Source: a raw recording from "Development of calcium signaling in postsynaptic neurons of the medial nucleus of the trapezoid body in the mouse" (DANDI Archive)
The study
MNTB neurons are auditory brainstem relay cells, each driven by a giant glutamatergic synapse, the calyx of Held. Calcium was imaged in slices from mice aged one day to three weeks, spanning hearing onset (about day 12), during receptor agonists or electrical stimulus trains, to ask how calcium signalling changes with age.

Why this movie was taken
It is one of many recordings, not selected for its content. This postnatal day 7 mouse (sex unknown) also has 10 and 50 Hz files; here stimulation is 100 Hz. Widefield GCaMP brightens as calcium rises. Left: fluorescence at fixed contrast, not bleach-corrected. Right: smoothed dF/F against a running 40 s median after linear detrending (black -4.7%, white +14%; dark grey is no change), so slow or sustained changes are suppressed. Background is not subtracted. Paired light and dark edges suggest movement; horizontal bands or uniform shifts may be optical. Motion is uncorrected. The 97 frames span 192.2 s, about 2 s apart (every second raw frame, 31-223 of 240), so brief events may be missed. Stimulus times and scale are not recorded; orientation may be rotated or mirrored. No structures are labelled.

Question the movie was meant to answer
Does fluorescence in MNTB cells change during the recording with 100 Hz stimulation at this age, and if so where, when and how much?

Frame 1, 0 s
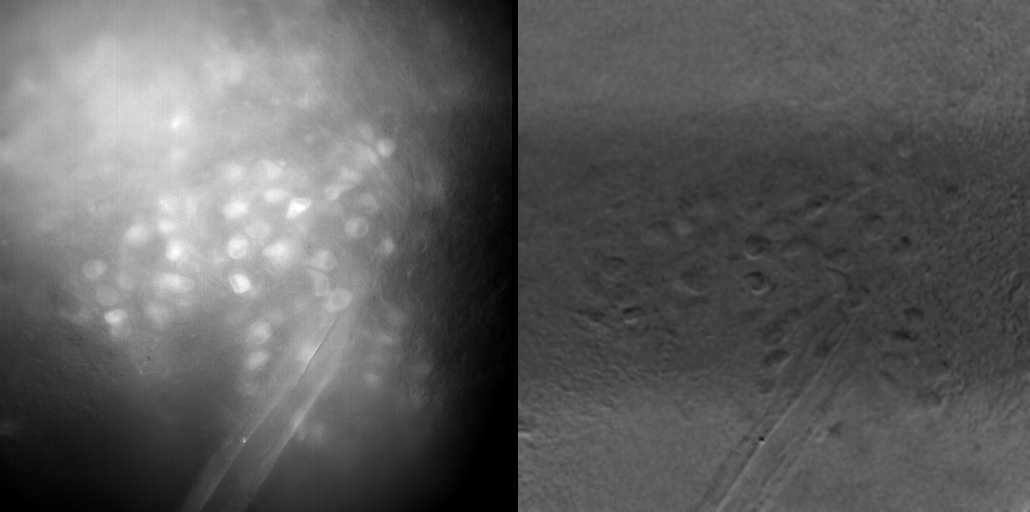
This is a living brainstem slice from a seven-day-old mouse, still several days before hearing onset. The cluster of rounded, GCaMP-bright cell bodies is probably the principal neurons of the MNTB, lying in hazier fluorescence from out-of-focus tissue. Each such neuron normally receives one calyx of Held, whose large glutamate release drives it to spike and, in the auditory circuit, to inhibit its targets with precise timing. Spikes and depolarization open voltage-gated calcium channels; NMDA receptors, prominent at this age in other work, and metabotropic receptors can add calcium, while pumps, exchangers and buffers remove it. A 100 Hz train tests whether the immature synapse can follow fast input and whether calcium accumulates. The tapered shaft ending among the cells is probably a glass pipette, perhaps the stimulating electrode.

The neurons look to be near rest. Their unequal brightness may reflect GCaMP expression and depth as much as resting calcium. No cell body shows a clear, whole-soma dF/F rise; several have paired light and dark rims, as expected if the tissue is slightly displaced. The darker band crosses cells and surrounding tissue alike, so it is more likely optical than a coordinated fall in calcium.

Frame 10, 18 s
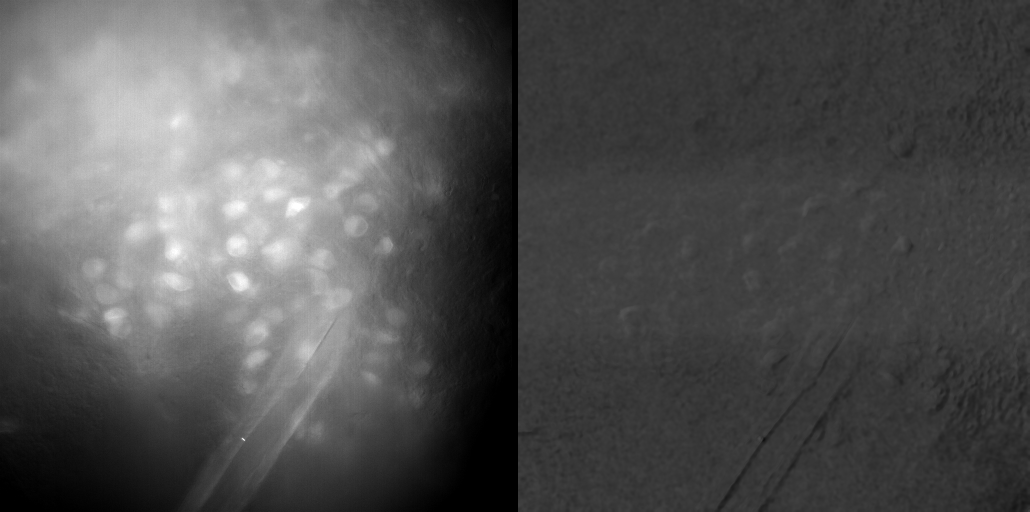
The MNTB neurons stay near their resting calcium level over these 18 s, with no soma brightening as a whole and no group of neighbours rising together. Calcium entry and removal therefore seem balanced, and there is no sign that a 100 Hz train has recruited the cells, although short transients could fall between frames. The quiet is plausible: in intact animals before hearing onset, bursts from the cochlea drive this pathway, but a brainstem slice has lost that input, so its calyces probably fire little unless stimulated.

The tissue far above and below the nucleus brightens by roughly 5% at 2-4 s and again, for a single frame, at 14 s, while the strip holding most principal neurons stays within a few tenths of a percent. The change is the same above and below and crosses cells, neuropil and pipette alike, which strengthens the optical reading. The paired rims around the somata nearly vanish by 8 s, then return faintly along with edges on the pipette, which has no calcium signal of its own; small shifts of tissue or focus explain this better than cell activity.

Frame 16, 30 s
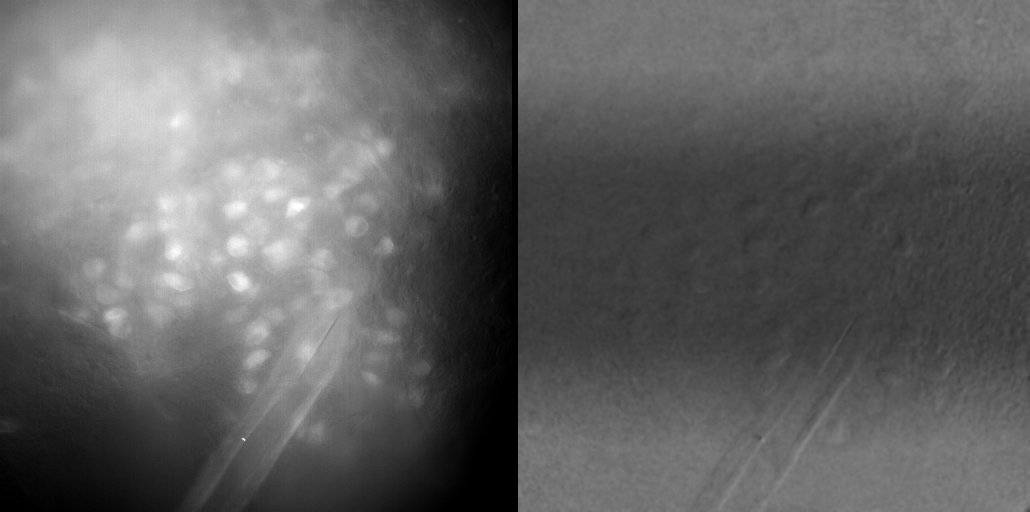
The MNTB neurons still show no calcium response: through 30 s no soma fills with a dF/F rise, and none brightens relative to its neighbours. The abrupt brightening at 30 s, roughly 3-4%, is not a good candidate for synaptic activation. It spans the full width above and below the nucleus, including cell-poor tissue and the pipette, yet spares the strip holding most of the principal neurons. Calyces driven by a train would produce the opposite pattern, with discrete somata rising among quieter neighbours. A brief change in illumination sampled unevenly by the camera probably explains it; whether it coincides with a stimulus cannot be told.

The somatic rims sharpen by 24 s together with the pipette edges, then almost vanish at 26 s, so tissue displacement remains the better reading. The train may not have started, may not have recruited these axons, or may have evoked calcium too small or brief to see here.

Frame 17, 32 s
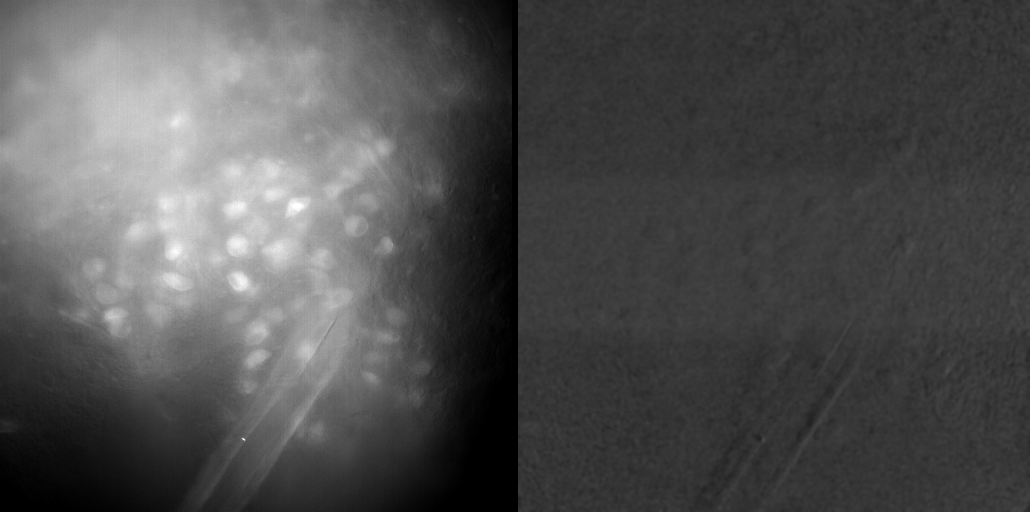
The MNTB neurons remain at resting calcium. The brightening above and below the nucleus is gone within one 2 s step, leaving dF/F near zero across the field and no soma lighter than the tissue around it. The speed alone does not exclude calcium, since GCaMP can relax within about a second after a short response. But if a train had loaded these neurons, any calcium still being cleared by pumps and exchangers should linger as bright cell bodies. Instead, cell-rich and cell-poor areas return together, and the strip over the nucleus goes from darker than its surroundings to very slightly lighter, which supports a momentary illumination change.

The rims around most somata have also faded, while the pipette edges persist, so a slight displacement of pipette or tissue probably remains. There is still no evidence that the calyces have driven their targets, although a transient confined to the gap between frames could have been missed.

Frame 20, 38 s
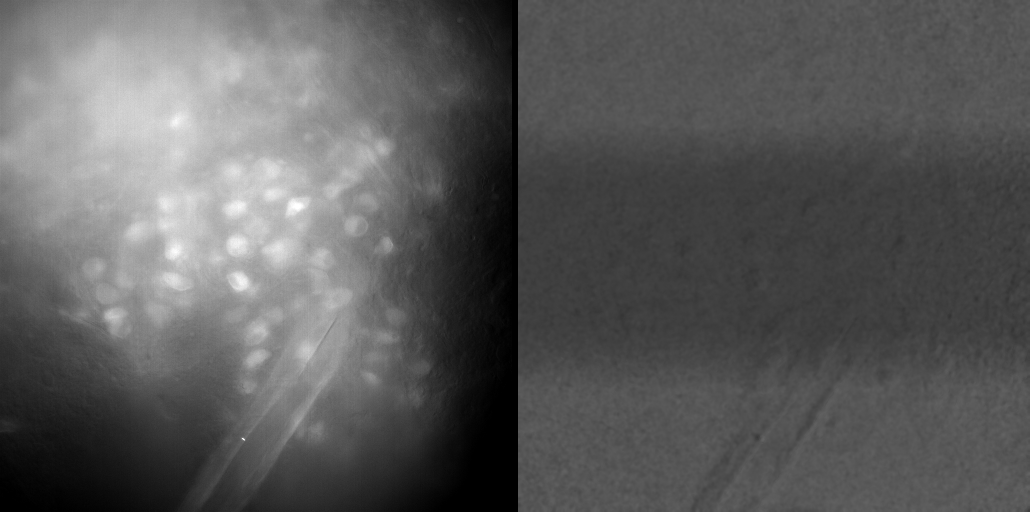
The MNTB neurons remain near resting calcium, and nothing slow follows the 30 s brightening. At 34 and 36 s every soma stays level with its surroundings. If that brightening had accompanied a strong train, one might expect a delayed calcium rise, since metabotropic glutamate receptors can release stored calcium over several seconds, but none appears here.

At 38 s the tissue above and below the nucleus abruptly brightens again, by roughly 2%, while the strip holding most principal neurons stays near baseline or slightly below it. The same straight-edged pattern has come and gone several times since the first seconds, cutting across cells, neuropil and pipette alike, so uneven illumination or exposure remains more likely than calcium entry. Neurons below the strip lighten only as much as the cell-poor tissue beside them, giving no sign of synaptic recruitment. The faint dark specks at some somata are weak and probably reflect slight displacement.

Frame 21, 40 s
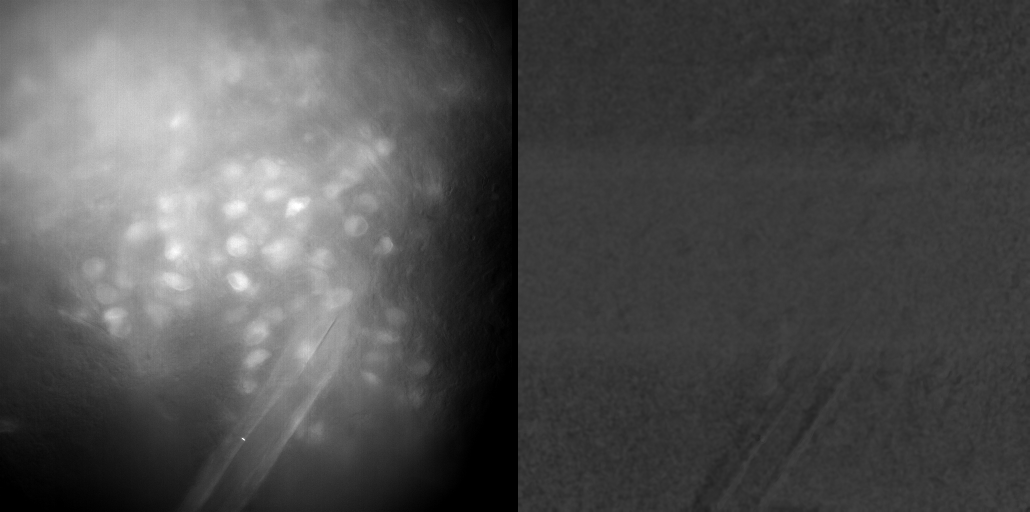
The MNTB neurons remain at resting calcium, with no soma standing out from its neighbours in dF/F as the second brightening ends. Within 2 s the tissue above and below the nucleus drops by roughly 2-3% and ends slightly darker than baseline, while the strip holding most principal neurons barely changes. Clearance after a calcium load would be expected to bring each active soma back at its own rate, depending on how much calcium entered and on its buffers, pumps and exchangers. Here cells, neuropil and cell-poor tissue all fall together and overshoot alike, so an illumination or exposure fluctuation still fits better than the end of a synaptic response.

The pipette edges persist although the somatic rims are almost absent, so the pipette has probably shifted slightly relative to the tissue. If a 100 Hz train has already been given, it has left no calcium build-up in these somata that lasts long enough to appear in the sampled frames.

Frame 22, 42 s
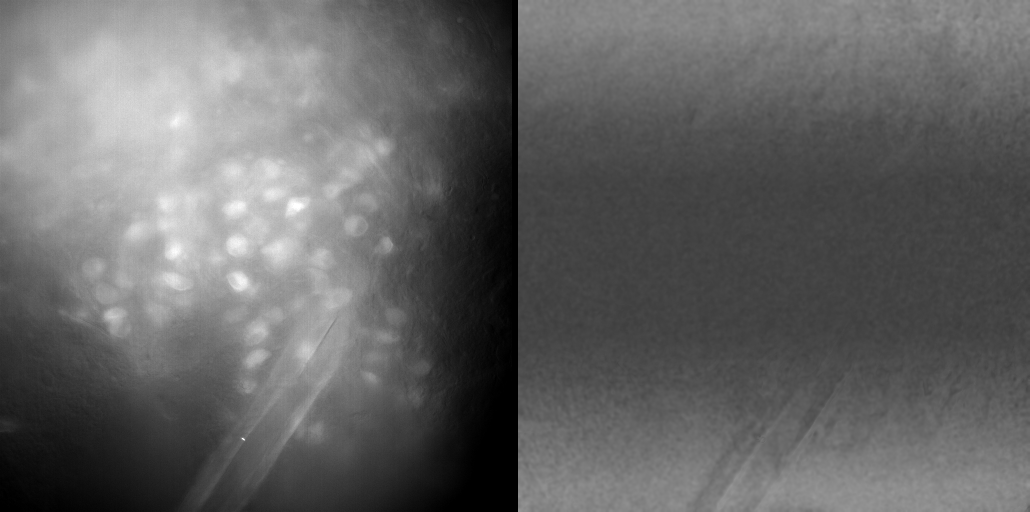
The MNTB neurons remain at resting calcium through another brightening of the tissue around them, stronger than those at 30 and 38 s. In the densest group of principal neurons dF/F stays close to zero, and no soma separates from its neighbours. Above and below, the signal climbs smoothly to roughly 5% at the far margins, with pipette, neuropil and the few lower somata lightening together.

No likely calcium source fits this layout. A train reaching the calyces should favour principal neurons, not spare most of them. A glial calcium wave or spreading depolarization could involve cell-poor tissue, but in other preparations these advance as a front over many seconds, whereas here both sides rise within one 2 s step and by nearly equal amounts, as mirror images about the middle of the field. No tissue boundary would impose that symmetry. A change in light or exposure that depends on distance from the middle rows, perhaps through camera readout timing, remains more likely. Its irregular recurrence, at 14, 30, 38 and 42 s, cannot be used to date a stimulus.

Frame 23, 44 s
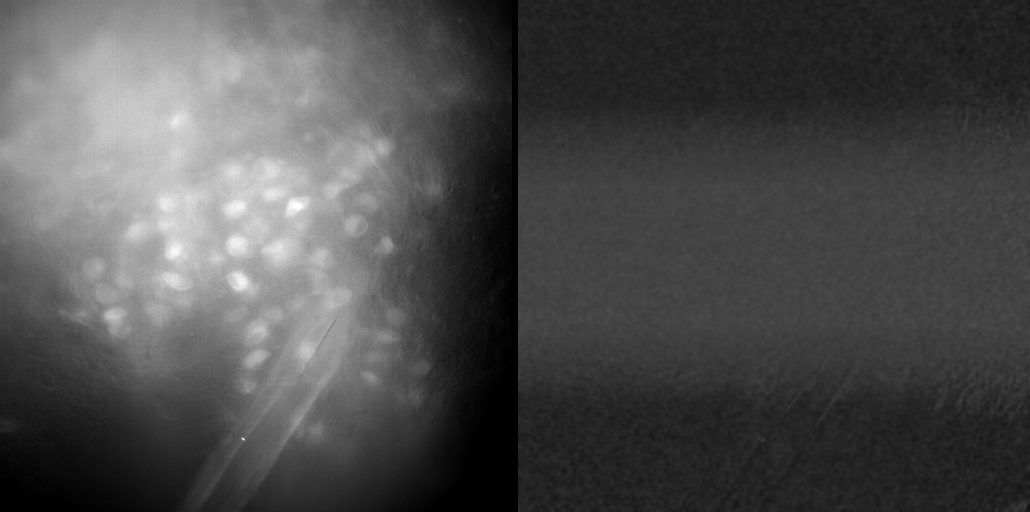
The MNTB neurons stay at resting calcium as the surrounding signal reverses. Above and below the nucleus, dF/F falls from as much as about +5-6% to roughly 2% below baseline within one 2 s step. The strip holding most principal neurons rises only slightly, to just above zero. That strip now looks brighter than its surroundings, but this should not be read as recruitment, because somata and the neuropil between them are equally light and no cell outline appears.

A real undershoot is conceivable: after a train, hyperpolarization or strong pumping could briefly take calcium below rest. It should then be confined to cells that had first loaded calcium, whereas here cell-poor tissue and the pipette darken equally. A light or exposure fluctuation remains the better explanation.

The rippled light and dark texture at the tissue edge beside the lower neurons is probably slight movement of tissue or focus. A 100 Hz response, if one has occurred, is still not detectable.

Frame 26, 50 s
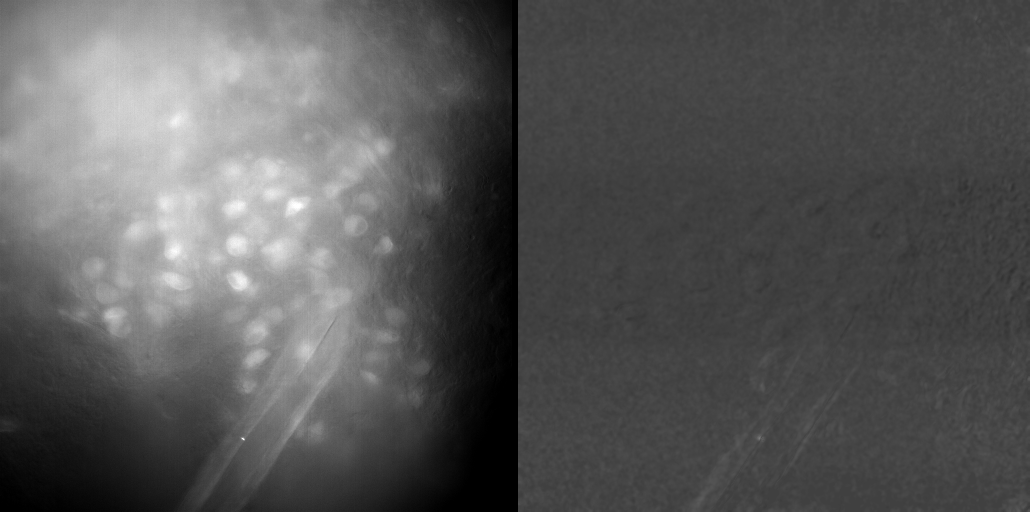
The MNTB neurons remain near resting calcium while the surrounding signal falls further and then recovers. At 46 and 48 s dF/F at the far margins drops to about -4% or lower, then returns to about baseline by 50 s, with the strip over most principal neurons close to zero throughout. A fall lasting several seconds could in principle be calcium extrusion after a load, but pumps should restore each cell gradually and at its own pace. Here cell-poor tissue, neuropil and lower neurons recover together within one 2 s step, which again favours a light or exposure change.

The one local feature is a faint light crescent at a few lower somata beside the pipette shaft at 50 s. Stimulated axons could recruit a few neurons, but the crescent is partial, about 1%, and appears with light pipette edges and dark flecks on other somata, so slight displacement is likelier. A calcium rise should fill these somata and then decay.

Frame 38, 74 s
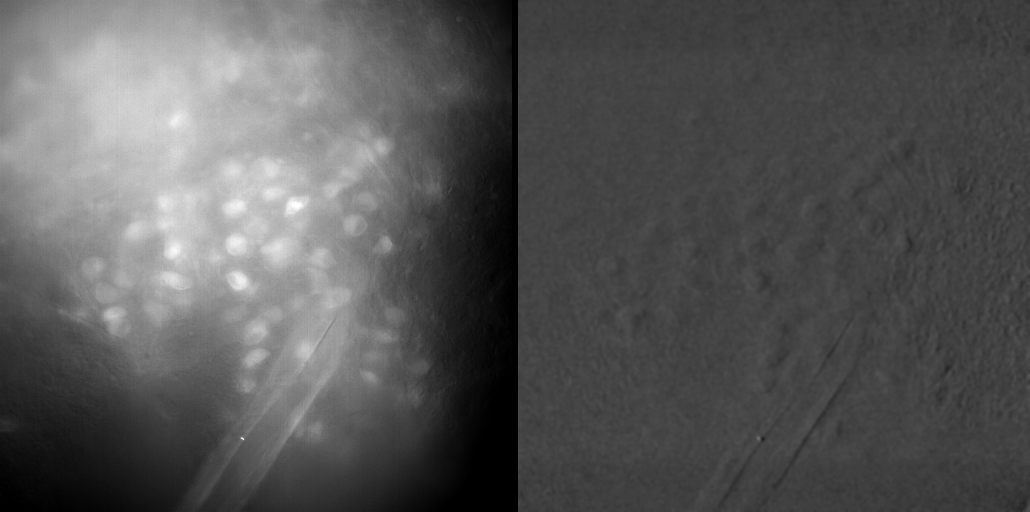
The MNTB neurons remain near resting calcium through 74 s: no soma fills with a dF/F rise, and their raw brightness looks much the same as at 50 s, so a large sustained build-up hidden by the running baseline is unlikely. The partial crescents on the lower somata beside the pipette did not grow into whole-cell signals. By 54 s they were part of paired light and dark rims across the nucleus, which supports displacement over recruitment of a few neurons.

The rims fade by 58 s, return strongly at 62-66 s, nearly vanish at 70 s and reappear faintly at 74 s. Pipette edges go from mainly dark to light and back to dark, so tissue, pipette or focus is probably shifting back and forth, perhaps with bath flow. Activity-driven cell swelling can also move tissue, but it should reverse more slowly and would not explain the matching pipette changes. The lightening confined to the far margins at 58 s again fits an optical fluctuation.

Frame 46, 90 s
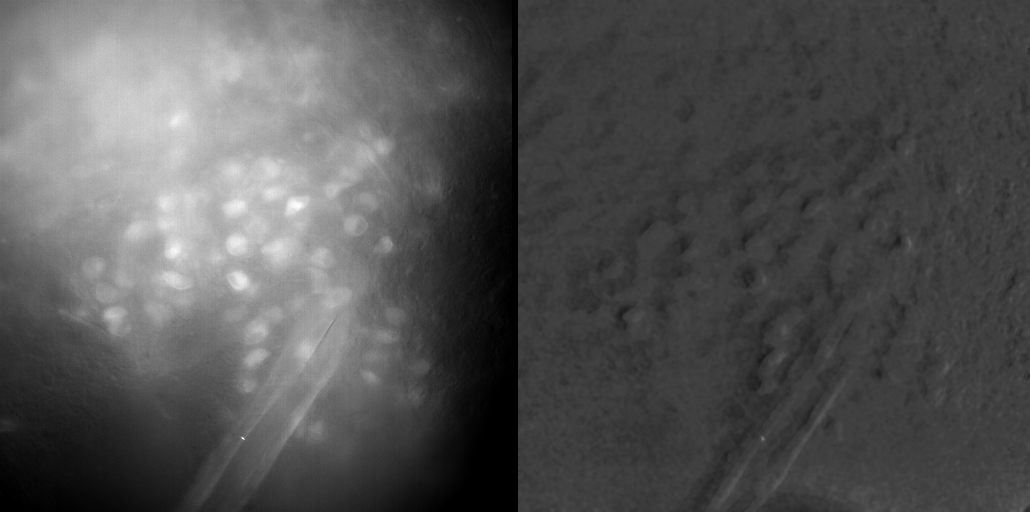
The MNTB neurons remain close to resting calcium through 90 s. From 76 to 80 s the nucleus is almost featureless in dF/F, and raw fluorescence over the principal neurons stays level to within about 1%, so no slow calcium load is building. The drop at the far margins at 82 s, to about -4%, has gone by 84 s and spares most principal neurons, like the earlier optical fluctuations.

Faint rims at 88 s sharpen at 90 s into dark crescents with lighter soma faces, while the pipette edges brighten and dark flanks appear beside them. In the raw fluorescence, however, the cells and pipette have hardly moved, no more than in the preceding seconds. The running baseline draws on frames on both sides of each time point, so most of this relief probably belongs to the baseline and is not a real displacement, a focus change or weak calcium entry at 90 s. No soma brightens as a whole, so there is still no sign that the calyces have driven their targets.

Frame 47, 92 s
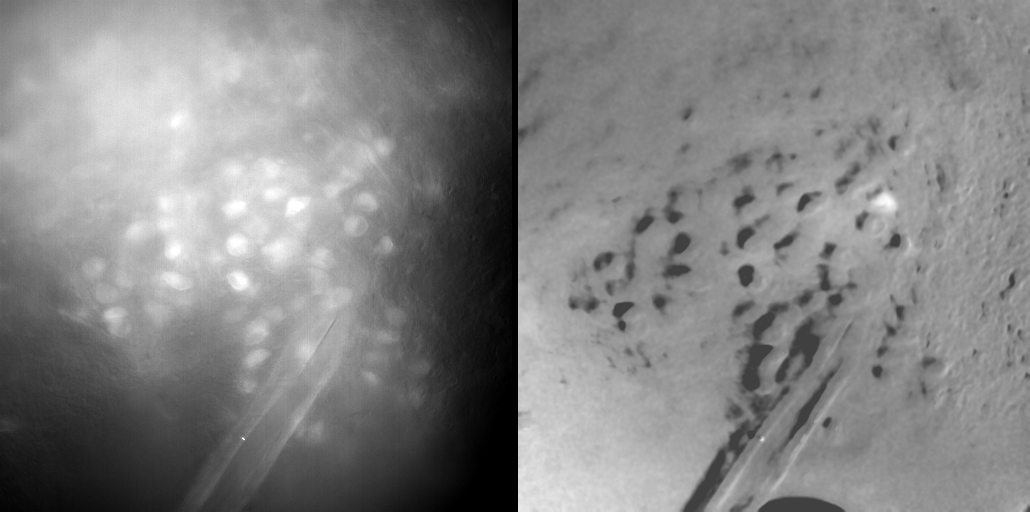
The MNTB now gives its first calcium response, probably to the stimulus train. Fluorescence rises across the field within one 2 s step, this time including the strip over the nucleus, and the gain in raw brightness is largest in the principal-cell region on the pipette-tip side, falling to about half or less at the periphery. Tissue away from the nucleus that was brighter at rest gains less, so a simple increase in light does not explain it. Recordings from other slices of this study, at 50 and 100 Hz, also brighten at this point of the recording, which suggests a shared stimulus time. Axons, calyces, dendrites and out-of-focus somata could all contribute to the diffuse rise of roughly 5-8%; cell-poor tissue looks as strong in dF/F partly because its resting brightness is low.

One neuron near the pipette-tip side is driven much harder. Its soma fills to about 12% above its brightness just before, roughly 5% of its brightness more than the tissue around it gained, as expected if its calyx made it spike and opened voltage-gated channels and glutamate receptors. The other somata, including the ringed one beside it, gain about as much as the haze around them, so they show little calcium entry of their own; the brightest soma reaches the display ceiling and cannot be judged. The cells have barely moved yet, so mechanical strain did not start the response. The dark somatic patches are a running-baseline effect, since those somata do not dim in the raw fluorescence.

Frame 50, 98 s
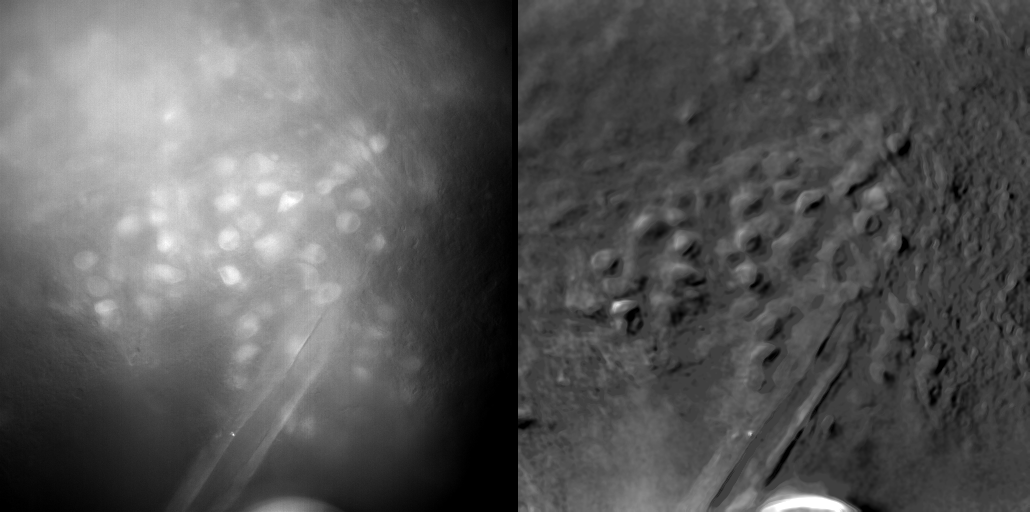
The MNTB response lasts through 94 and 96 s and then collapses. Against the brightness just before the rise, the principal-cell region peaks at 94 s, about 7-8% up on average and about 10% near the pipette tip, is still 6-7% up on average at 96 s, and is near zero by 98 s. Calcium removed quickly from axons, neuropil and deeper cells at the end of a train would fit. So complete a drop in 2 s is steep even beside other slices of this age, so an optical or refocusing contribution is possible.

The strongly driven neuron clears more slowly. Its soma holds about 15% above rest at 94 and 96 s, then keeps about 5% at 98 s, roughly 40% of its earlier excess over the tissue around it. A larger load in the cell body, handled by pumps, exchangers and buffers, would explain why it outlasts the haze. No neighbour shows a comparable whole-soma rise, so the train probably drove few in-focus somata strongly.

Cells and pipette jump together by about half a cell width between 92 and 96 s, after the calcium rise has begun, leaving light and dark somatic faces. The bright disc entering beside the pipette at 96 s is far too large for a neuron and is probably a gas bubble, perhaps released at the stimulating electrode; a similar round object appears in another stimulated slice.

